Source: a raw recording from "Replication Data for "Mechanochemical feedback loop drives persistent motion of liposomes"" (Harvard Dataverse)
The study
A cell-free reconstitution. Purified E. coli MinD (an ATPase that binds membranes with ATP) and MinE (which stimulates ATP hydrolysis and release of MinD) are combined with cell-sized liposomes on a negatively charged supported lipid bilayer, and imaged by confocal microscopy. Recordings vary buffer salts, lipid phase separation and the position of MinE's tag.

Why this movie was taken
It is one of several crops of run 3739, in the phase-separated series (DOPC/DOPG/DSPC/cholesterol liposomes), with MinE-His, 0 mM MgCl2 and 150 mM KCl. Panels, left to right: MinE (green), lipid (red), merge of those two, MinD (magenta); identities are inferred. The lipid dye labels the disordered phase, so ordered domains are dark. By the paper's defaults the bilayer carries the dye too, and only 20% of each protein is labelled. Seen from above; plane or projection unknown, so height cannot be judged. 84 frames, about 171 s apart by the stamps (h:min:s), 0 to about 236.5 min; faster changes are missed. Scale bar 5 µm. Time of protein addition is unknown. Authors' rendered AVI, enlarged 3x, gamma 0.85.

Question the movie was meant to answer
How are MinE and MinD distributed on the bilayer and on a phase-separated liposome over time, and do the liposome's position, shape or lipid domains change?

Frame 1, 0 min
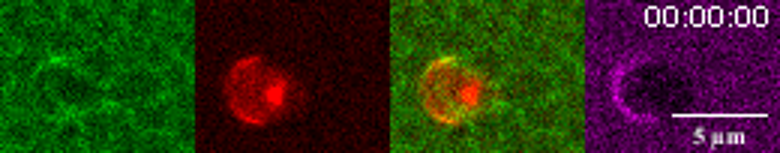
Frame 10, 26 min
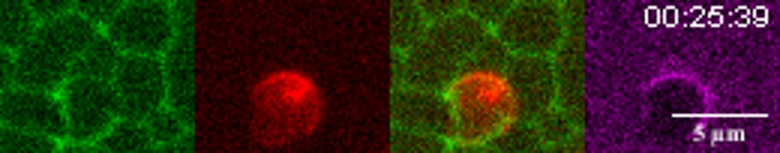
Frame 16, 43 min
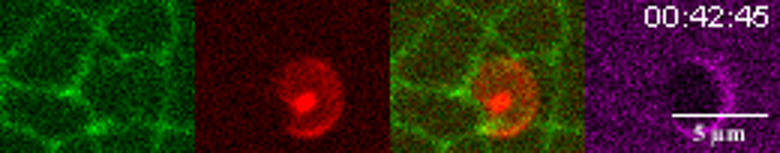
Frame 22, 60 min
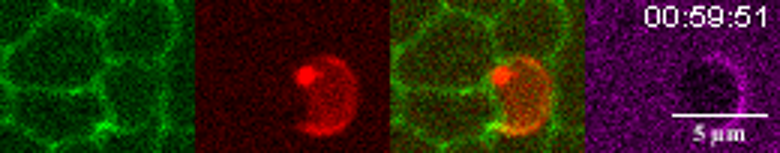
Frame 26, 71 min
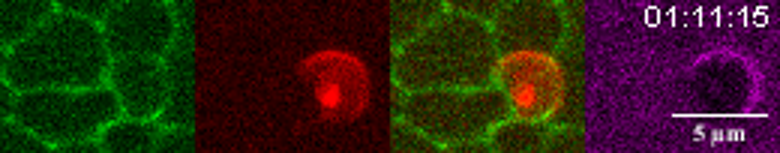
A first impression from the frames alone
The liposome travels with its MinD-bearing, disordered side leading and reverses when that side changes. Frames: the vesicle first drifts toward the MinD crescent. Crescent and dye-rich arc then swap sides by about 11 min and the vesicle heads back the other way. It doubles back again after the turn of over a third of a revolution at 86 to 108 min. The notes put about 85 to 95% of 11 min steps toward the crescent. The two-lobed object docked from 83 min and the distant mesh vertices do not travel with it, so stage drift or one uniform flow is unlikely. Known: Min patterns can move membrane-bound cargo in other reconstitutions (PMC6158289). Inference: a phase-separated vesicle confines MinD to one face and so carries its own polarity. That could steer it through uneven adhesion, a chemical gradient of bound protein, or lipid polarity alone. Locking of heading to lipid-domain orientation is not explained by the background.

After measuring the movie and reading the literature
Two-faced liposome crawls with its MinD side leading
Without any control lacking the proteins or their fuel, four of six filmed lipid bubbles with two kinds of membrane patch were seen to creep mostly towards the patch carrying the bacterial protein MinD, and one of them doubled back when that patch changed side; very probably this is the liposome motion that the dataset's own paper is about.

No recording without Min proteins or ATP is available, and 170 s sampling does not show whether the domain or the heading turns first. Cause is therefore untested; what follows is alignment.

The vesicle is two-faced: part of its membrane is disordered, dye-bright and rimmed with MinD, the rest ordered, dark and nearly free of MinD. The first reader said that it moves MinD face first and turns when that face turns. For frames 1-49 this is in the pixels. In non-overlapping 11 min blocks, 11 of 12 head towards the MinD arc and 10 of 12 lie within 60 degrees. It first goes down-left, doubles back to the right, climbs, and doubles back downwards, with the arc near each heading.

Could processing have made this? The plane is unknown and the AVI is rendered, and a bright arc can pull a centre. I used two centres with opposite biases. A still vesicle with a turning arc would give +0.56 for the MinD disc and -0.56 for the lipid outline; observed were 0.88 and 0.65. So the first is inflated, but the second cannot come from that bias. Distant mesh moved 0.1 um, so drift is out. The lipid-outline score is matched by 9% of time shifts at the longest lag, and a cruder circle fit by 14%.

In frames 49-84, beside a docked object, alignment is not clear: 3 of 5 or 4 of 6 moving blocks.

Other movies: 3 of 5 agree. Towards the MinD arc go 22 of 23 moving blocks in Fig-5, 19 of 19 in Combined-3739-3 and 11 of 13 in 3739-5 (upper planes). Against: MinD at bilayer level in 3739-5 is at chance, 7 of 13; the early lipid arc in Combined-3739-3 is far from the heading; a first, uncapped measure disagreed because of bright satellites. 3739-4 is almost stationary and unclear; 3838-2 could not be scored. So 4 of 6 vesicles fit, and only one doubles back.

Lipid and MinD arcs differ by just 12 degrees in the main movie, so lipid polarity alone could do it, and motion or trailing tethers could drag the ordered patch to the rear.

The dataset record's title is 'Mechanochemical feedback loop drives persistent motion of liposomes', and Fig-5.avi matches one of the paper's figures. I could not open the paper. The nearest that I opened, PMC7986748, shows MinDE doing mechanical work on flat vesicles, not travel. At most the repeated reversals with domain swaps, seen in one vesicle, may be undescribed; the finding is best filed as the paper's own.

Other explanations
1. Heading sets the domain: motion or a trailing tether drags the ordered patch to the rear. For: zero-lag peak; trails leave the notch in Fig-5 and Combined-3739-3. Against: none decisive. About 25% as a contributor, compatible with a feedback loop.
2. Passive motion of a two-faced vesicle (uneven adhesion, spreading, rolling) without Min activity. For: lipid and MinD arcs coincide (12 deg apart). Against: sustained over 1-3 h with course changes. Untestable here; about 12%.
3. Chance in slowly turning paths. For: few independent headings; lipid-outline null 9% at 4 frames; shifted nulls uninformative in Combined-3739-3 and 3739-5. Against: 4 of 6 vesicles. About 5%.
4. Centre pulled by the bright arc: the outline's bias predicts -0.56, observed +0.65. About 2%.
5. Stage drift or uniform flow: mesh 0.1 um. About 2%.

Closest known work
Nearest paper opened: PMC7986748 (passages). Same: MinDE on vesicles over a supported bilayer, mechanical work, adhesion-driven spreading, slower without MgCl2 and at lower KCl. Differs: flat vesicle stacks spread and tubulate; no travelling round vesicle and no lipid domains in the passages read.
PMC6158289 (passages): MinDE waves move membrane-attached proteins and DNA; no self-polarised vesicle.
Source paper, Nature Physics 2023: record only, not opened; same system and persistent motion in the title.
PMC12931262 (abstract only): stick-slip vesicle motion from an internal magnetic particle; different force.
PMC6823393 (abstract only): Min proteins made in liposomes deform them; no directed travel.
Left as possibly new, and only against what was read: one vesicle doubling back with its domain arc.

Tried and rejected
Lipid circle fit in the main movie: noisy, 0.52, null 14%. Brightness-weighted arcs in other movies: lipid arc -0.04 in Fig-5 and -0.27 in Combined-3739-3, MinD arc -0.47 in 3739-5; these went against the reading, but pointed at bright attached satellites, so I capped ring brightness at its median. That choice was made after seeing the first result and is a weakness. Capped lipid arcs still miss the first part of Combined-3739-3 (heading 44, arc 130). Shifted nulls there and in 3739-5 are not passed (41-49%) as headings turn slowly. A lead of arc over heading was sought and not found.

